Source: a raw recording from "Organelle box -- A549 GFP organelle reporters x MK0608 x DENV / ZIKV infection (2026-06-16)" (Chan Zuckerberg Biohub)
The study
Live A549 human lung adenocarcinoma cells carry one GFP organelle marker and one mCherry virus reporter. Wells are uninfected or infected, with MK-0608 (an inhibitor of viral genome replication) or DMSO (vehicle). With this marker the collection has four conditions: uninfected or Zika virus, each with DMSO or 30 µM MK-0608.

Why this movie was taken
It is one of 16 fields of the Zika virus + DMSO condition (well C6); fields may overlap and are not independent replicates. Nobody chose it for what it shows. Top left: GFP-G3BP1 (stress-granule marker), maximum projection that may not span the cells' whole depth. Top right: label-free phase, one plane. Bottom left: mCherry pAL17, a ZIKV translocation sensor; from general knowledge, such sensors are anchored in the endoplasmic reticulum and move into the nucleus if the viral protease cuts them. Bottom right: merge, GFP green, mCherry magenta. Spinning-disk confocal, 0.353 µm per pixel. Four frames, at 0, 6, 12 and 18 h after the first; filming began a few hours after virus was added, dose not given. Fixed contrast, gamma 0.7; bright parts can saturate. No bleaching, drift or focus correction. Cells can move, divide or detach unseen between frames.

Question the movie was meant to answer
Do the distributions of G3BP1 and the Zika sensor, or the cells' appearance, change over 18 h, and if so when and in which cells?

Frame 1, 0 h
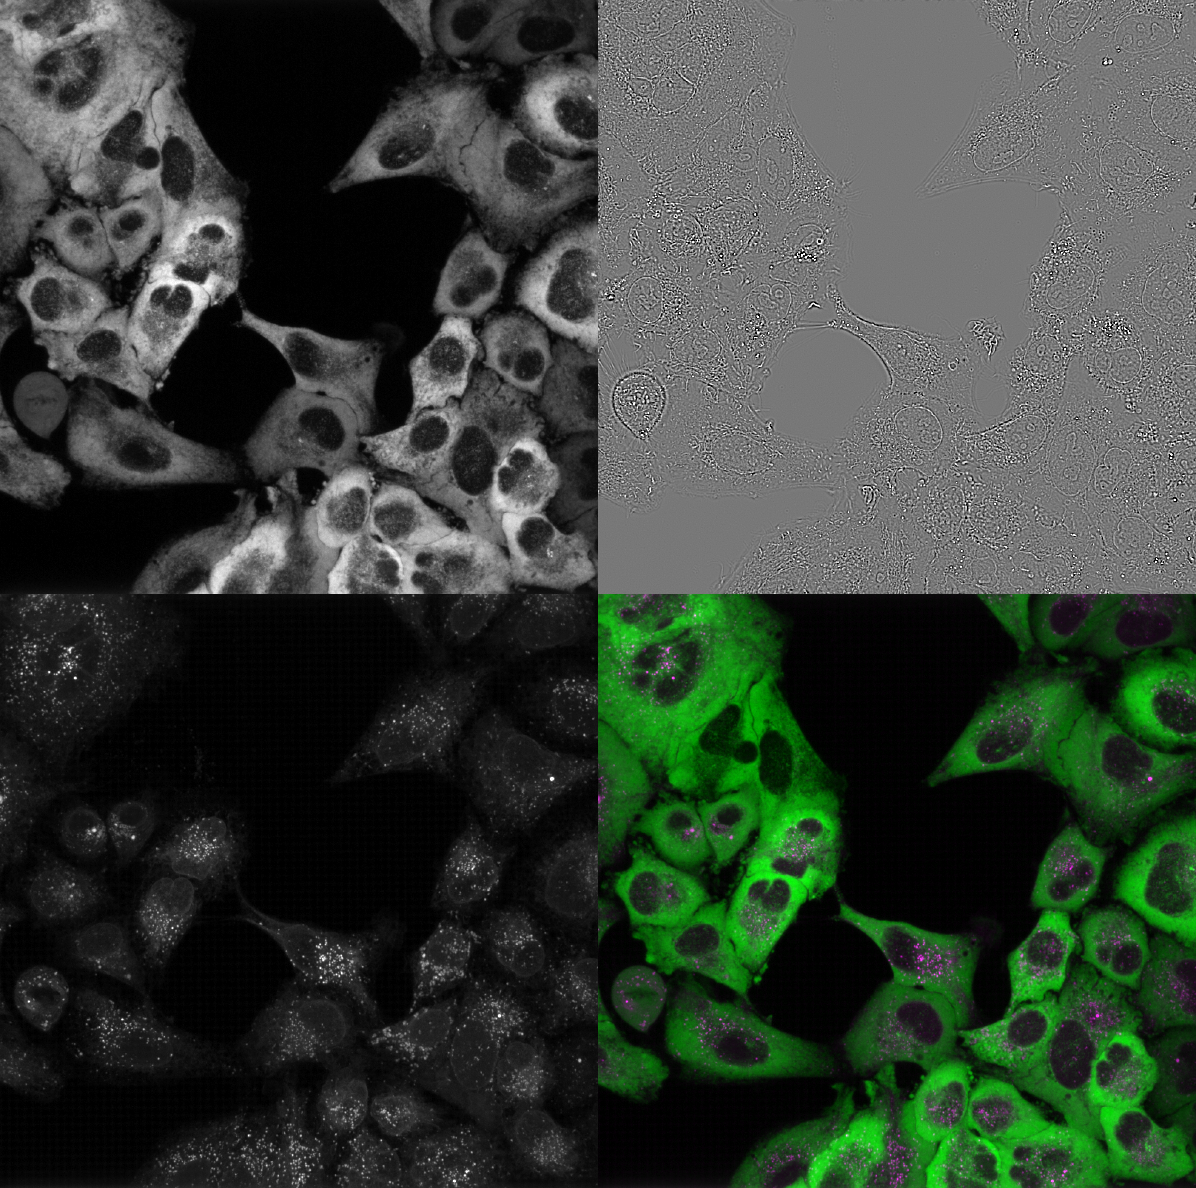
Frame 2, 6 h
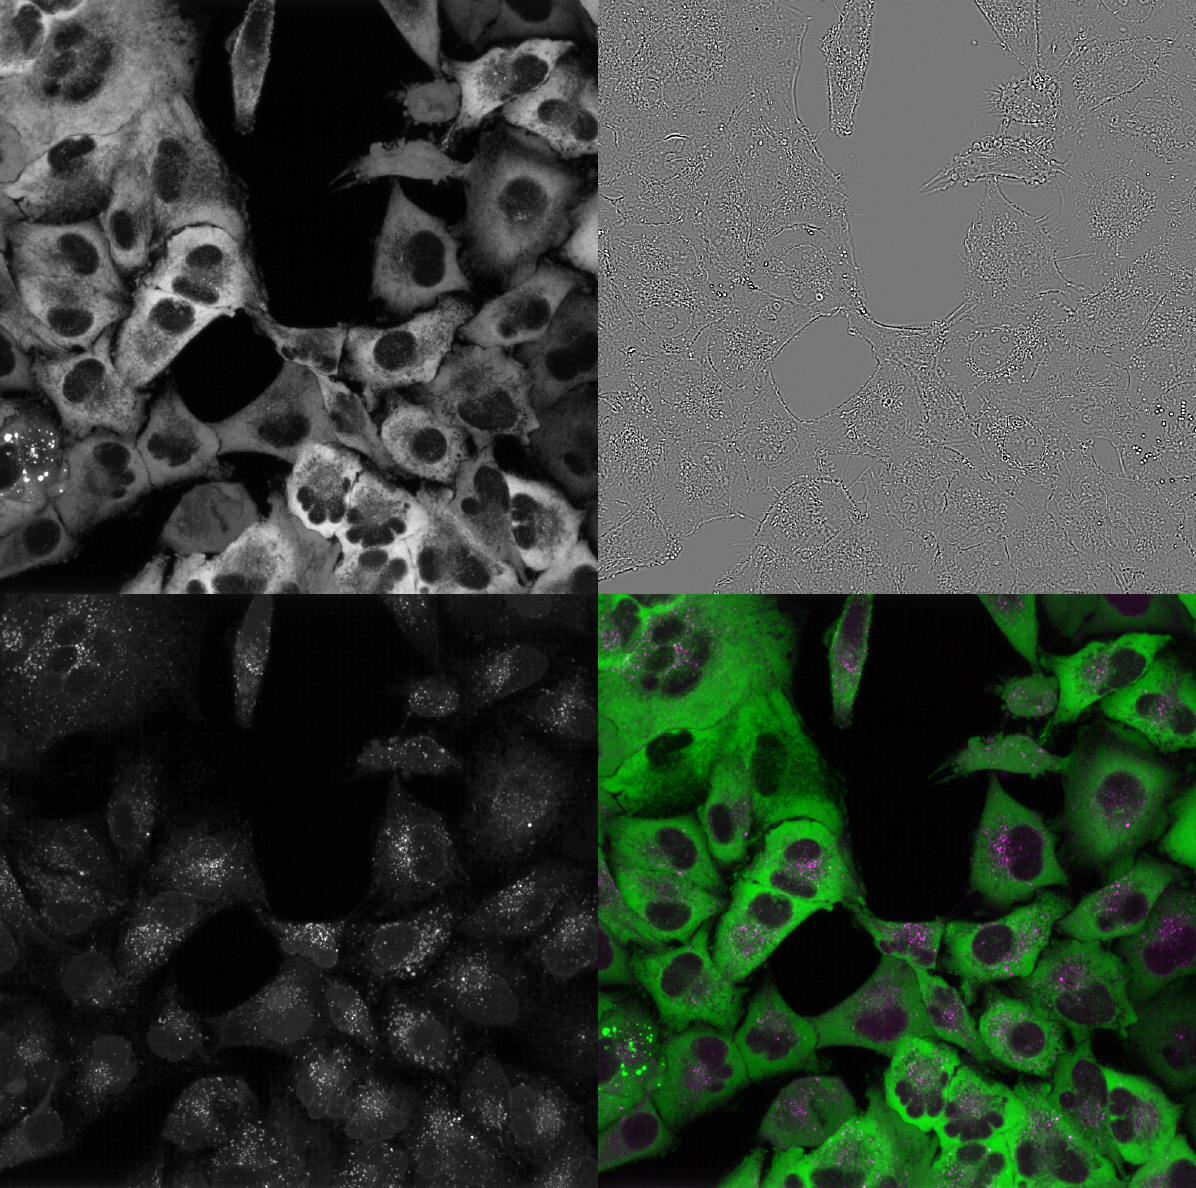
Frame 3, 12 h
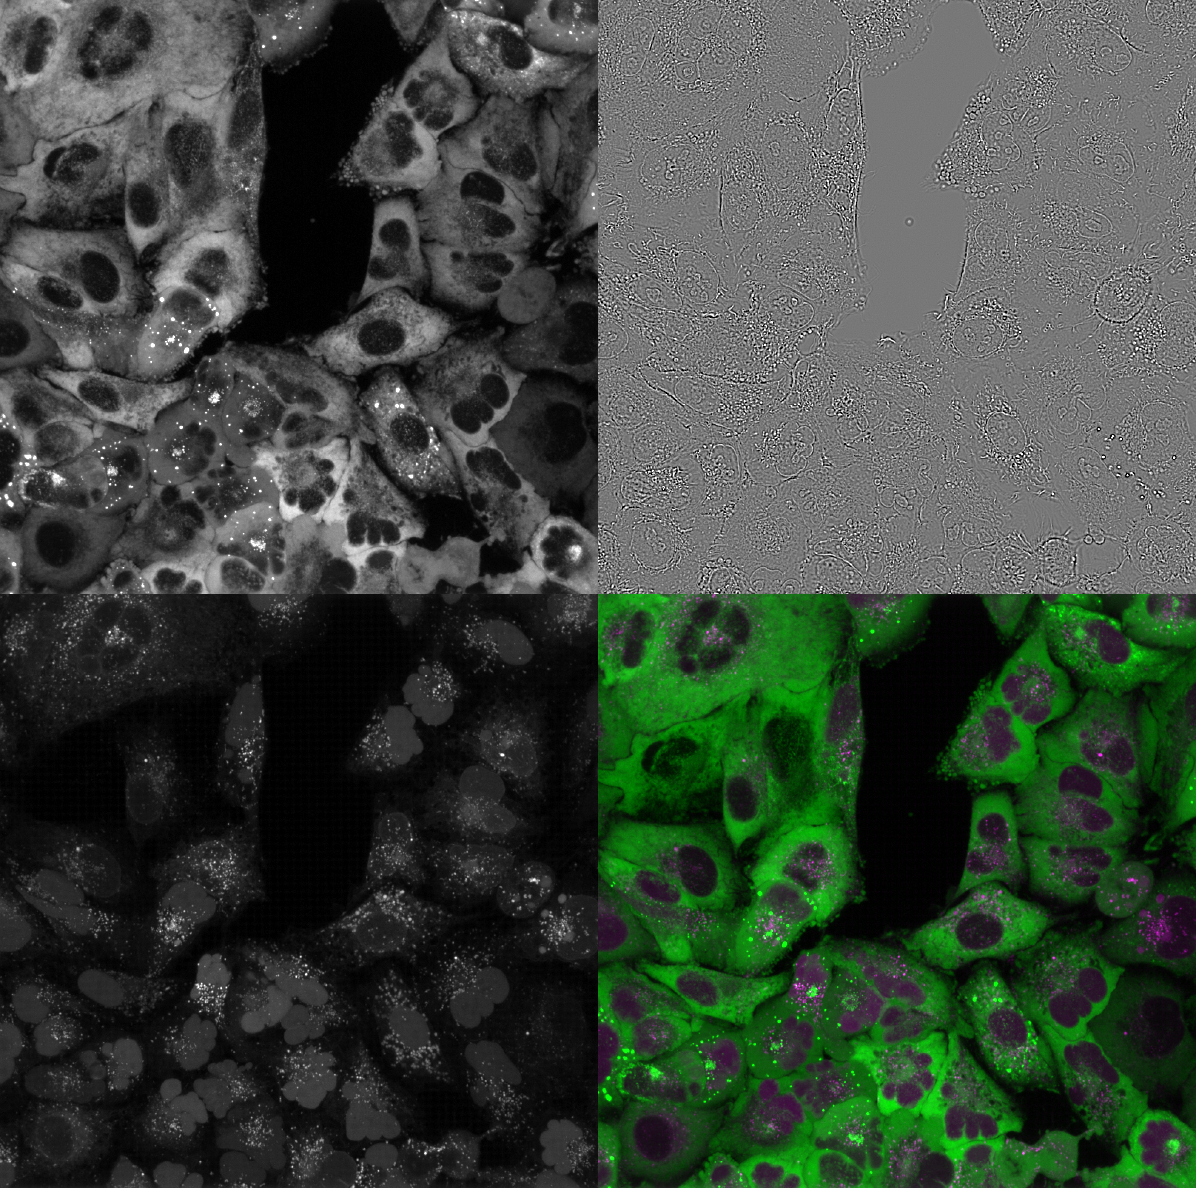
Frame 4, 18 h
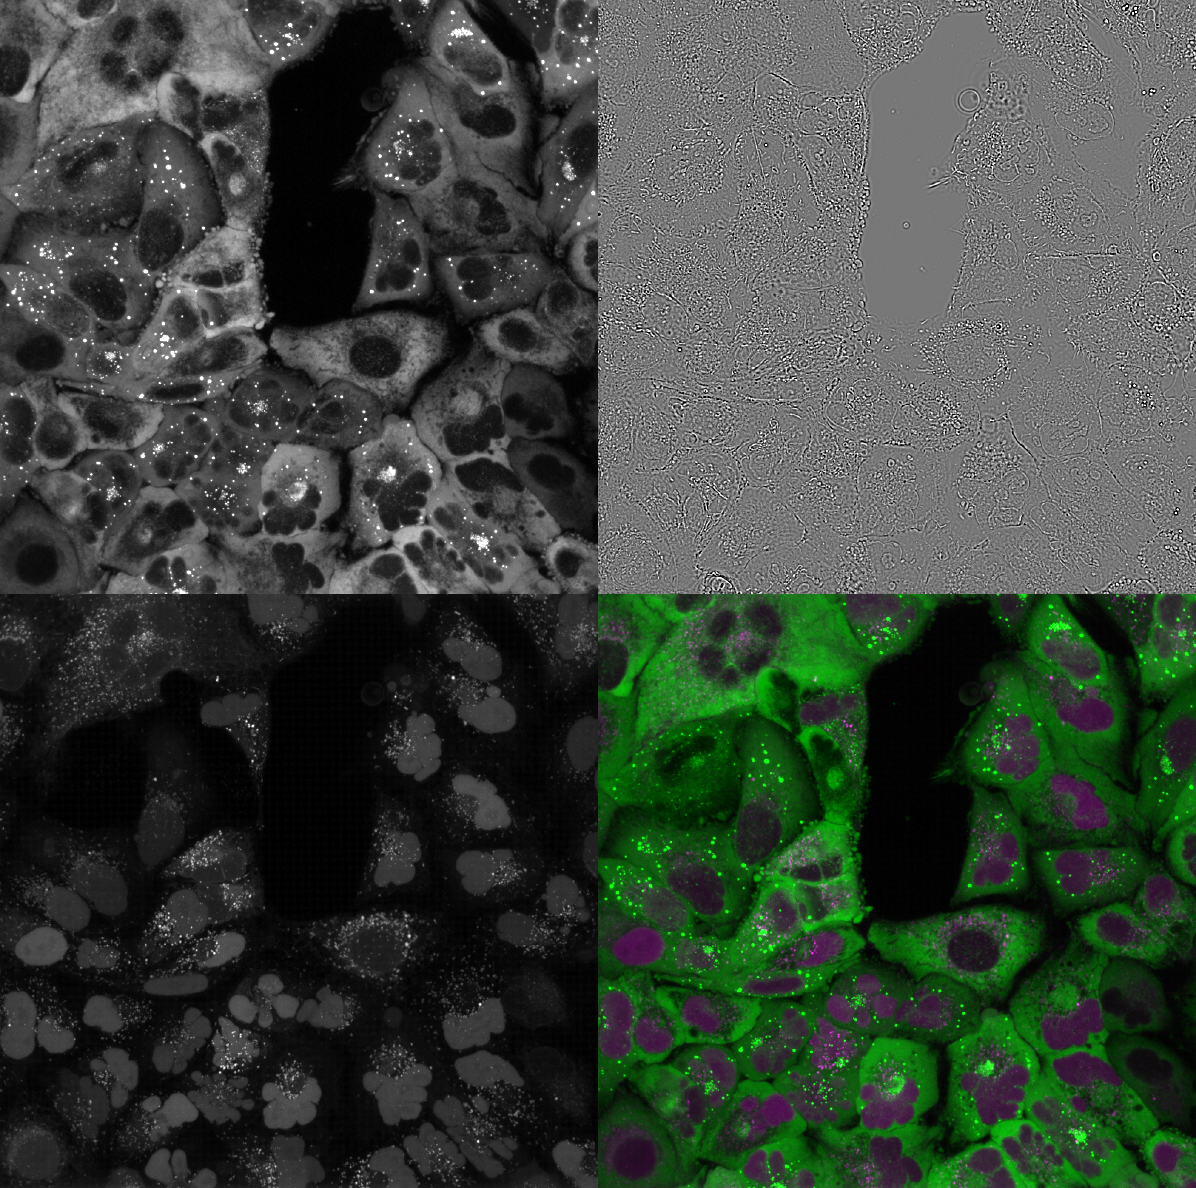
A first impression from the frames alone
A smooth juxtanuclear zone, distinct from granules, sits in the concavity of switched nuclei. At 18 h a kidney-shaped, sensor-filled nucleus at lower right curves around a rounded, fairly smooth G3BP1-rich patch. A strongly switched granule-free cell right of the gap has a crescent nucleus around a hazy zone that keeps some mCherry. This smooth zone differs from the round, bright granules elsewhere. Zika is known to build an ER-derived compartment beside the nucleus, and G3BP1 is reported to co-purify with its replication complexes, so the zone could be that compartment. It could also be the Golgi/centrosome region or thick cytoplasm in a pre-existing cleft, since lobing is common without virus.

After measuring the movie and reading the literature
G3BP1 patches beside dented nuclei in Zika-infected cells
In the Zika-infected well some cells gather the stress-granule protein G3BP1 into a disc, ring or grainy patch in the hollow of a dented nucleus, where the virus is known to build its replication compartment, but these movies cannot show that the patch is that compartment, and uninfected cells have smaller, similar-looking spots.

Zika virus rebuilds the endoplasmic reticulum into a compartment beside the nucleus, and G3BP1, best known from stress granules, is reported there. Is the G3BP1-rich zone in dented nuclei real, and is it that compartment?

The deciding tests could not be run. Nothing here marks viral RNA, ER, Golgi or centrosome, there is no soluble GFP reference, and GFP is a maximum projection that could overlay planes or merge granules. The identity of the zone is therefore untested.

The zone itself is seen. At 18 h the kidney-shaped, sensor-filled nucleus at lower right curves round a smooth disc of 59 µm², 2.2 times its surroundings; a nearby lobed nucleus holds a ring. In 12 hand-picked patches across three fields of one infected well, 11 exceed the 90th percentile of their surroundings by at least 1.3 times. The zone is not one clean class: some patches are smooth, others granular, and they grade into granule clusters. Sensor haze is raised in 7 of 9 measurable patches but not in the large disc. Two further patch cells show no sensor at all, so bleed-through is not the general cause.

The controls weaken the link to infection. Shuffled tiles gave focal patches in 22 of 186 candidates in Zika + DMSO, 1 of 59 in Zika + MK-0608 and 6 of 78 in uninfected fields. The measured uninfected spots are mostly smaller and weaker, but two broader hazes of 21 and 42 µm² occur. At earlier frames 8 loosely scored tiles came from drug-treated fields. An automated pocket test separated conditions only weakly (16/57, 8/41 and 3/40 above 1.5) and missed the visible disc. No drug effect is claimed.

In 3 of 3 followed regions the sensor was nuclear at 12 h and the bright patch was seen only at 18 h, but other cells had patches by 12 h, and cell identity is presumed.

The best explanation, about even odds, is that the larger discs and rings are G3BP1 at the viral compartment. Published work describes a toroidal or spherical compartment beside a bean-shaped nucleus, and G3BP1 colocalising with double-stranded RNA. Most patches here are smaller than the reported main compartments. A normal Golgi/centrosome region and merged granules remain live rivals.

The record has no paper. The ingredients are in print, nearest PMC6613768. What is left as new is a live view of such patches beside a protease sensor, in one well: a new case of a known kind.

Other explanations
1. Normal Golgi/centrosome region, or cytoplasm in a pre-existing cleft (about 25%). For: 6 uninfected tiles (at least 2 from one cell); three measured spots are 8-9 µm² at 1.49-1.62x the ring 90th percentile, one hazy patch is 21 µm² at 1.46x and another 42 µm² at 1.25x; lobed nuclei occur without virus. Against: no control spot measured reached 1.7x, whereas 9 of 12 infected patches did or came within 0.05; rings and large discs not noticed in controls.
2. Merged or unresolved granules, including RNase L-dependent bodies (about 20%). For: 30 granule-cluster tiles, all in Zika + DMSO; patches grade into them; A549 cells form small G3BP1 bodies after dsRNA. Against: the large disc and C6_10 (30,398) lack bright granules in the zone.
3. Projection, saturation or a dying cell (about 5%). GFP is a maximum projection: it cannot add up thickness as a sum would, but can overlay planes, merge granules at different depths and fill a cleft. C6_10 (30,398) looks degenerating and (388,474) saturated. Not testable without the stack.

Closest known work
Nearest: PMC6613768 (opened, passages): fixed Huh7, one day of Zika; G3BP1 strongly colocalises with dsRNA, partly with NS5, with envelope protein, and co-isolates with replication complexes (Figs 5, 6). Same: G3BP1 at the replication site. Differs: fixed, other cell line, no time course, no disc in a nuclear hollow in the passages read.
PMC8699624 (opened, passages): SNB19 cells; toroidal or spherical ER viroplasm beside a bean-shaped nucleus, 79% of infected cells at 24 h. Same: shape and place. Differs: no G3BP1 in the passages read.
PMC10754076 (opened, passages): live perinuclear ER compartments, 50-300 µm²; ER marker, HeLa.
PMC13517270 (opened, passages): NS3 alone builds a spherical compartment; no G3BP1 passage returned.
PMC9640912 (opened, passages): protease reporter with perinuclear ER gain in live dengue-infected cells; not G3BP1.
PMC10830107 (opened, passages): G3BP1 condenses viral RNA; stress granules and RNase L bodies.
PMC7708840 and PMC11962251 (abstracts only): Zika ER matrix; review of viruses using G3BP1.
Left as new: only a live-cell view of G3BP1 patches in nuclear hollows together with a protease sensor, in one well.

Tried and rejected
A centre/annulus peak detector was swamped by cell edges. Shuffled montages at 18 h: 22/186 Zika + DMSO, 1/59 Zika + MK, 6/78 uninfected; I scored them, several tiles show the same cell, and granules betray infection, so only partly blind. The one MK tile (214,453) is a small spot with mCherry puncta round it, 1.14x the ring mean.
Earlier-frame montage, scored loosely for spots, patches and clumps: 16 tiles Zika + DMSO, 8 Zika + MK, 1 uninfected. So focal G3BP1 spots do occur with MK-0608, and there is no clean time course.
Pocket test, pockets above 1.5x: Zika + DMSO 16/57 at 18 h (6/39 at 0 h), MK 8/41, uninfected 3/40. Medians 1.17, 0.94 and 1.02 in that order; p=0.054 v MK, 0.035 v uninfected, 0.059 v 0 h, on non-independent nuclei. It fires at 0 h and in controls, and the only pocket near the visible disc scored 1.11, so it failed its positive control.
First crops used wrong coordinates and were discarded.

